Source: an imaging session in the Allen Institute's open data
# A motor cortex neuron that could already do the task, and then fell quiet

In this session a mouse earned water with the activity of one neuron in its motor cortex. It succeeded 59 times in a row, although the task was made harder twice, and then missed 20 of the next 27 trials. That looks like a skill gained and lost within thirteen minutes.

The cells suggest something else. Before the first trial, the chosen neuron was already bursting often enough to earn every reward, in step with partners scattered across the imaged cortex. The task mostly changed when those bursts came. Late in the session the neuron and its partners fell quiet together, a few other cells became more active, and the start cue still reached the cortex but no longer set off lasting activity or signs of movement. A slow dimming of the image turned this lapse into outright failure. For about a minute near the end, the bursts came back at full size.

## The circuit and the experiment

Layer 2/3 of motor cortex combines sensory and thalamic input with input from its own neurons, and feeds the deeper cells that send commands out of the cortex. It is usually hard to say which of its neurons matter for a behaviour. A brain–computer interface settles this by making reward depend on one cell, the conditioned neuron. Daie and colleagues (2026, bioRxiv preprint) found with this task that mice typically improve over tens of trials, that the conditioned neuron gains more activity than most of its neighbours, and that local connectivity changes. In their protocol the experimenter picks a cell that is already active and sets the threshold from its resting signal.

The mouse here was a seven-month-old, water-restricted male with its head fixed. Its earlier training is not recorded, so it may have known the task. A two-photon microscope recorded calcium signals, an indirect measure of firing, about 110 micrometres deep in primary motor cortex, probably near the top of layer 2/3. The field held 212 neurons with usable activity, of unidentified type. The mouse carried the gene-editing enzyme Cas9, but the records name no targeted gene, so nothing here can be attributed to one.

After 84 seconds of recorded rest came 86 complete trials. Each began with a cue: the water spout drew back and a sound played. Whenever the conditioned neuron's fluorescence exceeded a fixed threshold, the spout stepped closer, faster for a brighter signal. If it arrived within ten seconds, a lick released water. The excess over threshold needed for a given speed was nearly doubled at about trial 16 and doubled again at about trial 28, giving easy, medium and hard settings.

Signal sizes below are percentage rises above a cell's baseline fluorescence. A burst is a distinct peak of at least 50%. All measurements come from this one session.

## 1. Resting activity was enough to win every trial

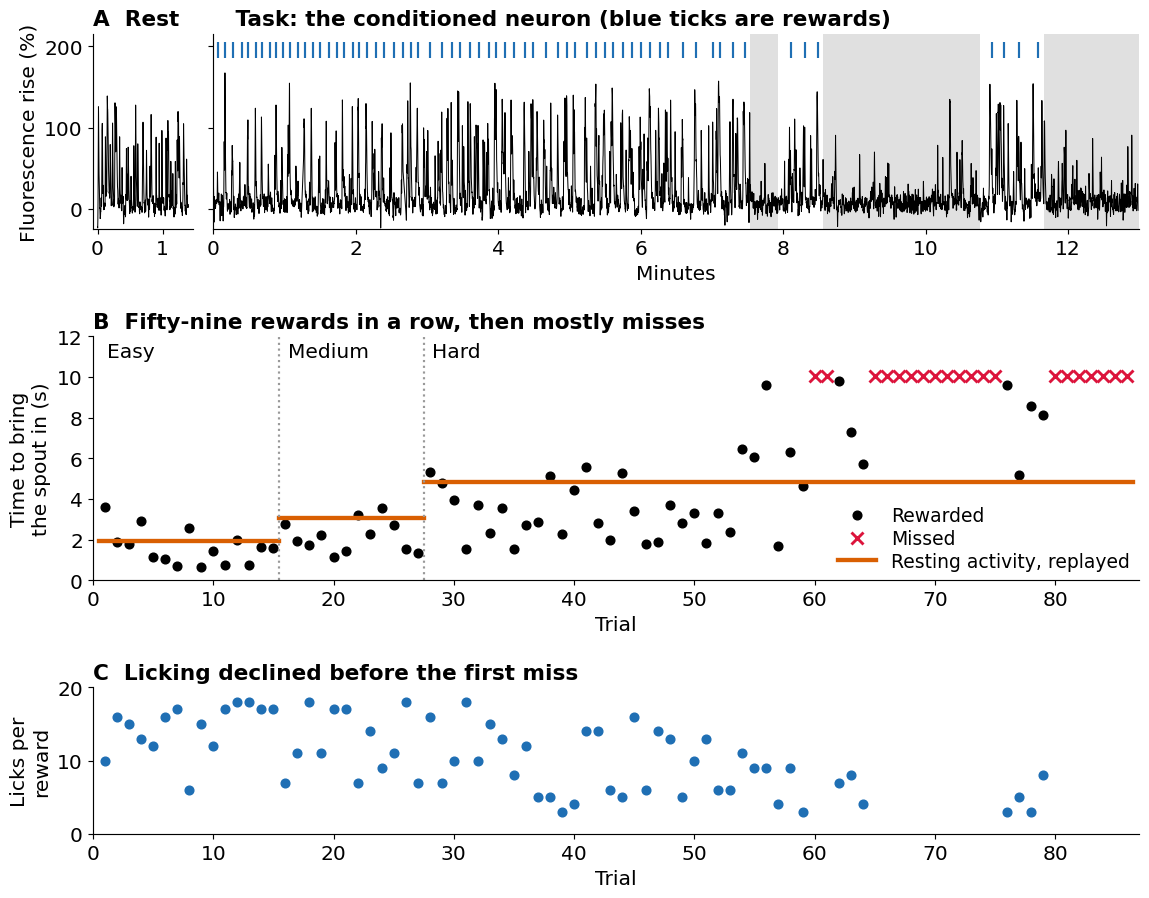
At rest the conditioned neuron produced 22 bursts a minute. A typical burst lasted half a second and nearly doubled the cell's fluorescence (panel A).

The spout followed this cell so faithfully that any stretch of its activity can be replayed to see what it would have earned. On trials not used to calibrate it, such a replay gave the right outcome every time and matched arrival times to a median of 0.16 seconds. Replayed resting activity brought the spout in from every starting point tried, even on the hard setting. Measurement noise helped, because the threshold lay so near baseline that 15% of images crossed it between bursts. Those quiet stretches alone would have sufficed on the easy and medium settings, and often on the hard one.

The 59 straight rewards are therefore no evidence of learning. Speed says more (panel B). On the easy setting the spout arrived in a median of 1.6 seconds, not reliably faster than the 1.9 seconds expected from rest. On the hard setting, in trials 28 to 53, it arrived in 3.1 seconds against an expected 4.8. The neuron was doing something useful, but there was little pressure on it to change, since its ordinary activity would also have been paid.

## 2. The neuron belonged to a scattered group before the first trial

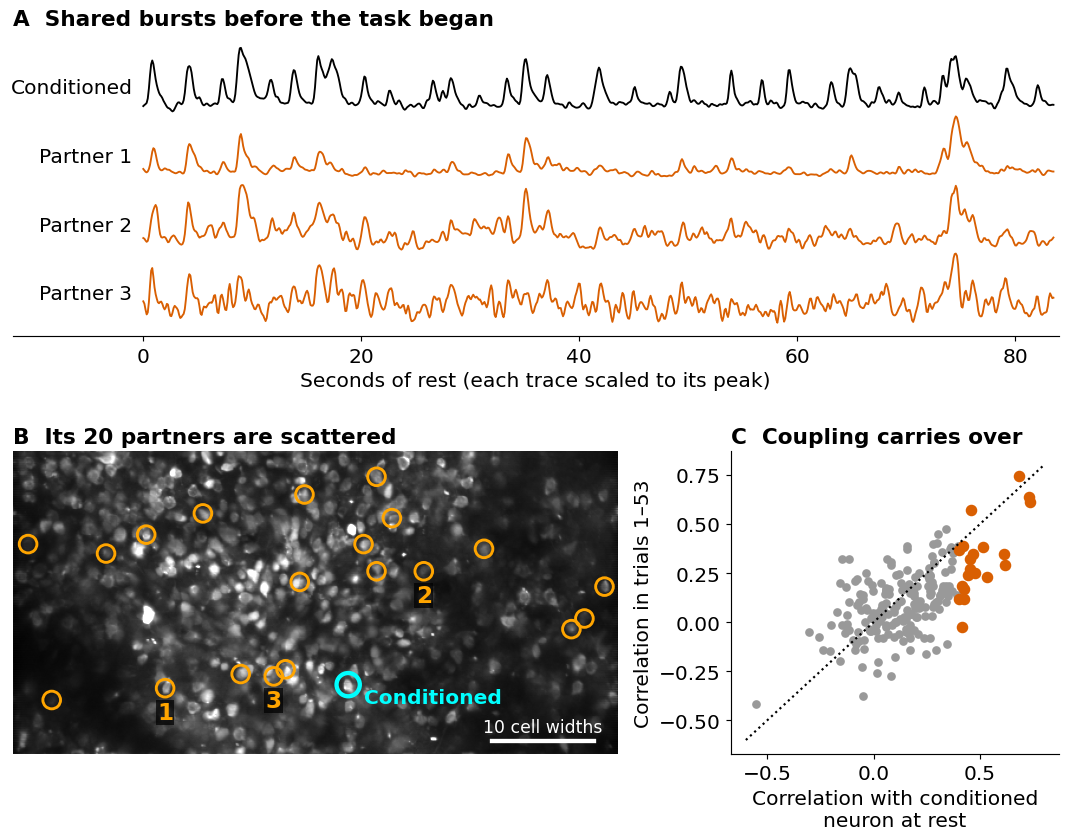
Twenty neurons rose and fell with the conditioned neuron at rest, with correlations above 0.4, a level that even the best-matched cell rarely reached by chance. These partners, the upper end of a continuous range, stayed coupled to it during the first 53 trials, with a median correlation of 0.31 against 0.09 for the remaining cells. The three strongest had correlations of 0.69 to 0.74 at rest and 0.61 to 0.75 in the task.

Those three lay 7, 13 and 18 cell-body widths away, too far for light from one to be mistaken for another. The partners as a whole were no closer to the conditioned neuron than other cells were. Across all pairs in the field, distance mattered little. The mean correlation was 0.12 for immediate neighbours, about 0.08 at intermediate distances and 0.06 for the most distant pairs.

The group had a small core and a loose fringe. Once licking, brain motion and the background glow of surrounding tissue were accounted for, the three strongest partners kept correlations of 0.43 to 0.62, while the median partner kept only 0.10. Most partners thus shared a widespread fluctuation, and a few shared something more specific.

Common input is the simplest explanation, perhaps reinforced by connections within the core. That input may be tied to movement. Bursts at least a second away from any cue or spout contact came with a small but reliable shift of the brain, under a micrometre, as would happen if the mouse moved. The shift did not create the bursts. During resting bursts the cell's green calcium signal rose by 90%, while its red fluorescence, recorded at the same time, changed by 1%. My guess is that the mouse reached this neuron through a familiar action that recruits the whole group.

## 3. The task rescheduled the bursts without adding any

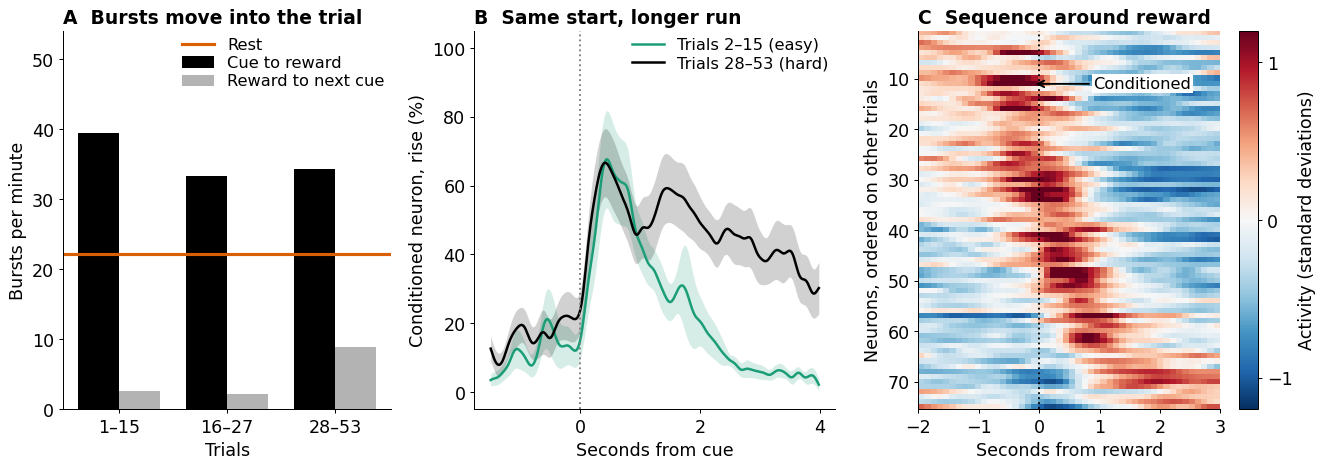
Over the first 53 trials the conditioned neuron burst 16 times a minute, somewhat less often than at rest. Its mean signal was 27% in both conditions. What differed was timing. It burst 35 times a minute between cue and reward, and fewer than 6 times a minute between reward and the next cue (panel A).

The rules exaggerate this contrast, because bursts bring on the reward and a new trial waits for the cell to be quiet. But the link to the cue is real. A burst peaked within a second of the cue on 64% of trials, against 37% of arbitrary seconds at rest. Had the hard trials started at random moments in the same activity, the spout would have needed 4.4 seconds, nearly as long as with resting activity. Timing therefore supplied most of the advantage.

This timing appeared very early. In the first 0.8 seconds after the cue, the signal averaged 3% on trials 1 to 4 and 65% on trials 5 to 15. Four trials cannot distinguish fast learning from a mouse settling into a routine it already knew.

Some evidence points to further learning. From the easy trials to trials 28 to 53, the neuron's mean signal rose from 18% to 33%. Relative to each cell's variability, this gain was the third largest among the 212 neurons. Its partners barely changed, going from 35% to 37%. This resembles the selective increase that Daie and colleagues describe. Its median burst also grew, from 82% to 116%, although with only about 20 bursts on the easy trials that difference is borderline.

Other evidence argues for caution. The early response to the cue was no larger on hard trials than on easy ones (panel B), and the burst rate between cue and reward did not rise. Replayed at one fixed difficulty, the first 53 trials showed no steady gain in speed. Roughly a third to a half of the extra activity arose because the neuron kept bursting until water came, and water now came later. A drive that starts with the cue and stops at reward would do this without any synaptic change. More came from bursts between reward and the next cue, which earn nothing and rose from about 2 to 9 a minute.

## 4. Other cells took over around reward

Seventy-five neurons, 35% of the population, followed a time course around reward that repeated across alternate trials, where about two would be expected by chance (panel C above). About a tenth of nearly inactive structures did so too, so some of these time courses may come from brain motion. Twenty of the neurons peaked before the rewarded lick, 43 in the second after it, and 12 later still. The conditioned neuron was among the early cells, peaking about 0.4 seconds before reward. Most of its partners peaked after it.

From 0.5 to 2.4 seconds after reward, the conditioned neuron almost stopped, bursting 2.4 times a minute, about a tenth of its resting rate. The 12 late cells were most active in this pause, and 11 of them were negatively correlated with it. They did not simply track the tongue, since their activity was no greater on trials with more licks.

The circuit thus passed through approach, contact and a period after reward, with different cells leading in each. The pause could reflect local inhibition or the end of the input that drives the approach. Calcium signals cannot separate these. Part of the order is also imposed by the task, since the conditioned neuron's own activity brings on the reward.

## 5. The collapse was selective and reversible

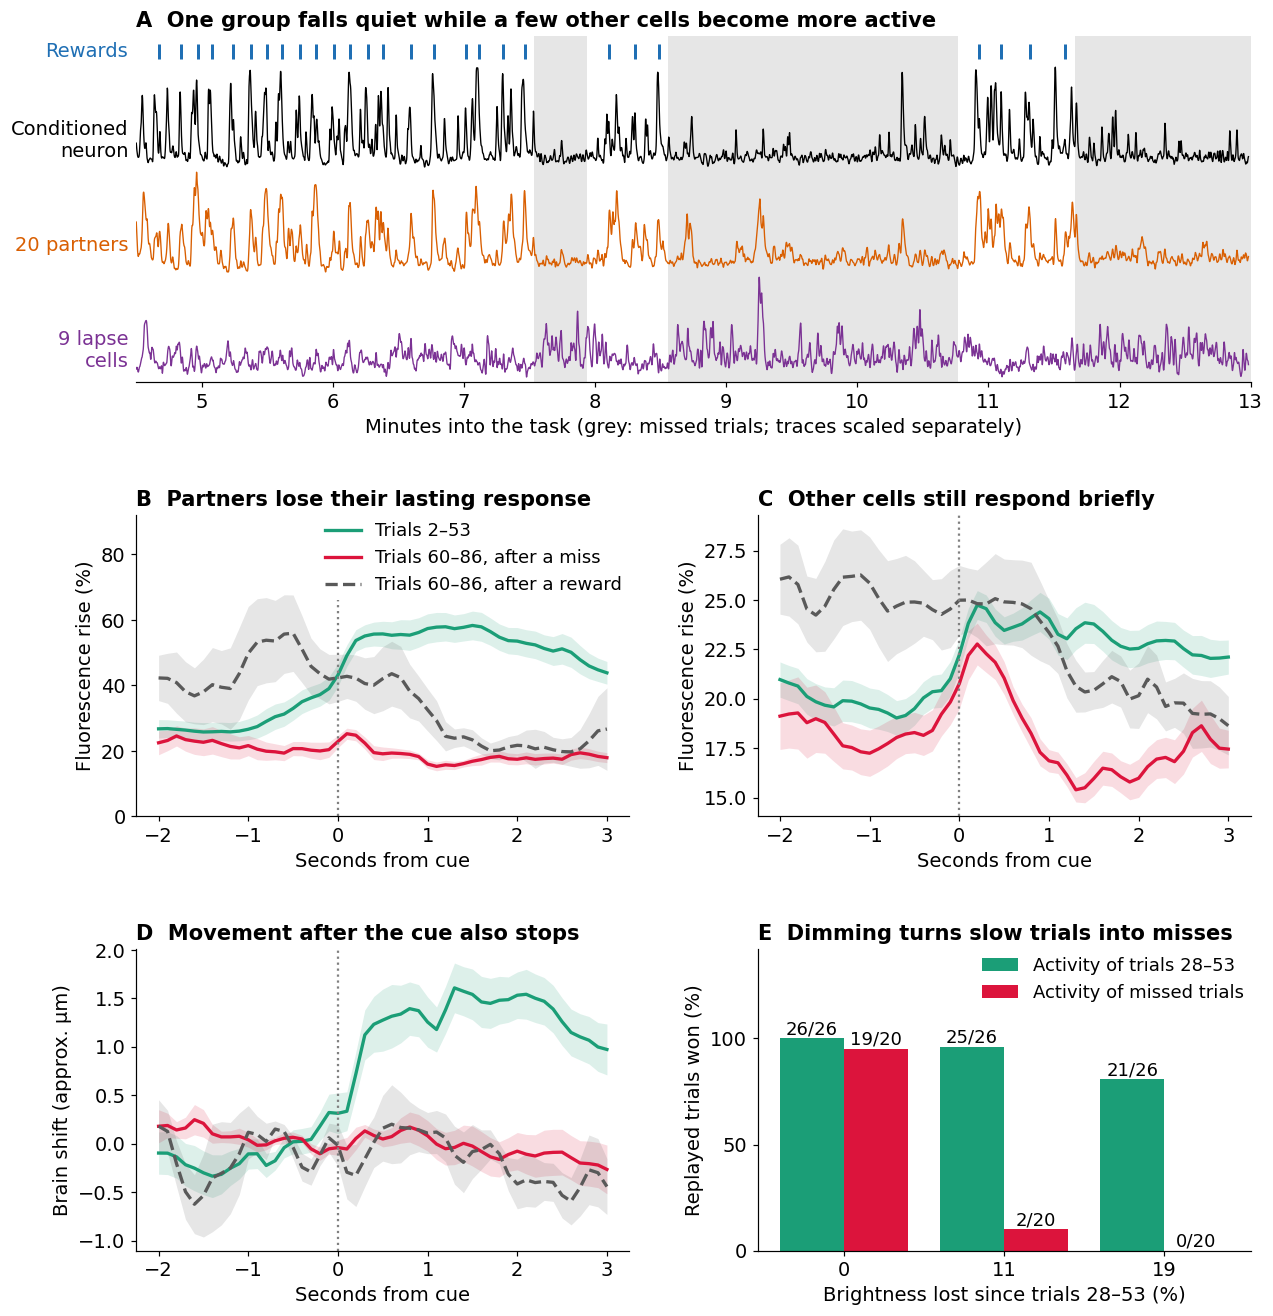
The spout began to arrive more slowly at trial 54, and the first miss came seven and a half minutes into the task. On missed trials the conditioned neuron burst only 6.5 times a minute, less than a third of its resting rate. Low activity in that cell is built into the definition of a miss, so the other cells are more informative.

The partners, identified from rest alone, lost half of their signal, while the population as a whole lost 19%. In all, 23 neurons were reliably less active on misses than in the first 53 trials. The more closely a cell had followed the conditioned neuron at rest, the more it tended to lose (rank correlation 0.37).

Nine scattered neurons clearly went the other way (the lapse cells in panel A). Their mean signal rose from 16% to 26%, close to their resting level of 25%. They may be cells that are held down while the mouse works and released when it stops. The lapse was not simply a return to rest, however, because at rest the conditioned neuron had been busy too.

After eleven consecutive misses, the conditioned neuron burst eight seconds into trial 76, and four rewards followed. During these trials it burst 19 times a minute, with a median size of 123%, as large as in its best period, though the bursts were no longer concentrated between cue and reward. Its partners recovered with it. Then all fell quiet again. Across the late part of the session, nearly all of the 23 declining cells were more active on rewarded trials than on the surrounding misses, and eight of the nine lapse cells were less active. Damage, bleaching or a steady drift of focus would not reverse in this way.

A change in the animal's state is the likely cause. Licking had been waning for minutes, from a median of 16 licks per reward on easy trials to 10 in trials 28 to 53 and 5 for the last seven rewards. Brain motion on missed trials was about half its earlier size, partly because there was no drinking. Fading thirst, fatigue and discouragement at the harder setting all fit. The mouse had not lost all interest, since it collected every reward that came within reach, usually within a fraction of a second. Other work shows that task engagement goes with a cortex-wide change of state that includes somatomotor areas (Jacobs and colleagues, 2020, Current Biology). Here the change fell very unevenly on neurons in the same small field.

## 6. The cue still arrived, but its effect no longer lasted

While the mouse was succeeding, the cue had two effects. Fluorescence across the field rose quickly, reaching half its peak roughly 70 milliseconds after the sound. The conditioned neuron and its partners then stayed active for seconds.

From trial 60 onward these effects came apart (panels B and C above). The 191 cells outside the group still gave a quick response with the same timing, averaging 2.6 percentage points against 4.2 earlier. The partners' response in the first half second fell from about 20 points to about zero. One to two seconds after the cue, they had previously been 25 points above their level before it. After the 19 late cues that followed a miss, when the spout had less far to draw back, they showed no lasting rise. Before the eight that followed a reward they were already active, and this activity died away after the cue.

The loss was not total. The conditioned neuron still burst within a second of 11 of the 27 late cues, about half of them following a reward, where about four would be expected by chance. But these bursts were smaller, 69% against 116% for earlier bursts after the cue.

The quick response probably reflects the sound or the moving spout, and it also appeared in the tissue between cell bodies. The lasting response went with signs of movement (panel D). In trials 2 to 53 the brain shifted by a micrometre or so after the cue, even before the spout was in reach, and larger shifts came with larger responses in the partners (rank correlation 0.59). After late cues the shift was gone. The missing activity may therefore belong to an action that the mouse no longer made, as a command for it or as feedback from it. This cortex could still register the cue without turning it into sustained activity.

## 7. Dimming turned slow trials into misses

The interface compared raw brightness with a threshold that never moved. Between trials 28 to 53 and the missed trials, structures with little activity dimmed by 11% and the conditioned neuron's baseline dimmed by 19%. The dimming was patchy, reaching 17% in structures near that neuron, so most of its loss was probably optical. Its baseline began to sink away from the threshold at about trial 54, just as the spout slowed, and noise did less and less to push the spout along.

Replay separates the two causes (panel E above). The vigorous activity of trials 28 to 53 would still have won 25 of 26 trials with 11% dimming, and 21 with 19% dimming. The feeble activity of the missed trials would have won 19 of 20 at the cell's earlier brightness, though slowly, in about eight seconds, and mostly through noise crossing the threshold. With 11% dimming it would have won only two.

Neither change alone accounts for the run of failures. They may also have fed each other. A dimmer cell moves the spout more slowly, slower rewards give the mouse less reason to work, and less work leaves the cell quieter still. The session is consistent with that loop but cannot establish it.

## What this says about the circuit

The conditioned neuron behaved as a member of an existing, dispersed group, probably tied to movement, whose activity began with the cue and ended after reward. Good performance came mainly from using that group at the right moment, perhaps with a modest increase in the size of the neuron's own bursts. When performance collapsed, the group remained able to produce the same activity, but it was rarely recruited. In this mouse, the hit rate seems to have reflected the animal's state and the brightness of one cell far more than anything the circuit had learned or forgotten. Whether any synapses changed remains open, because connections were not measured.

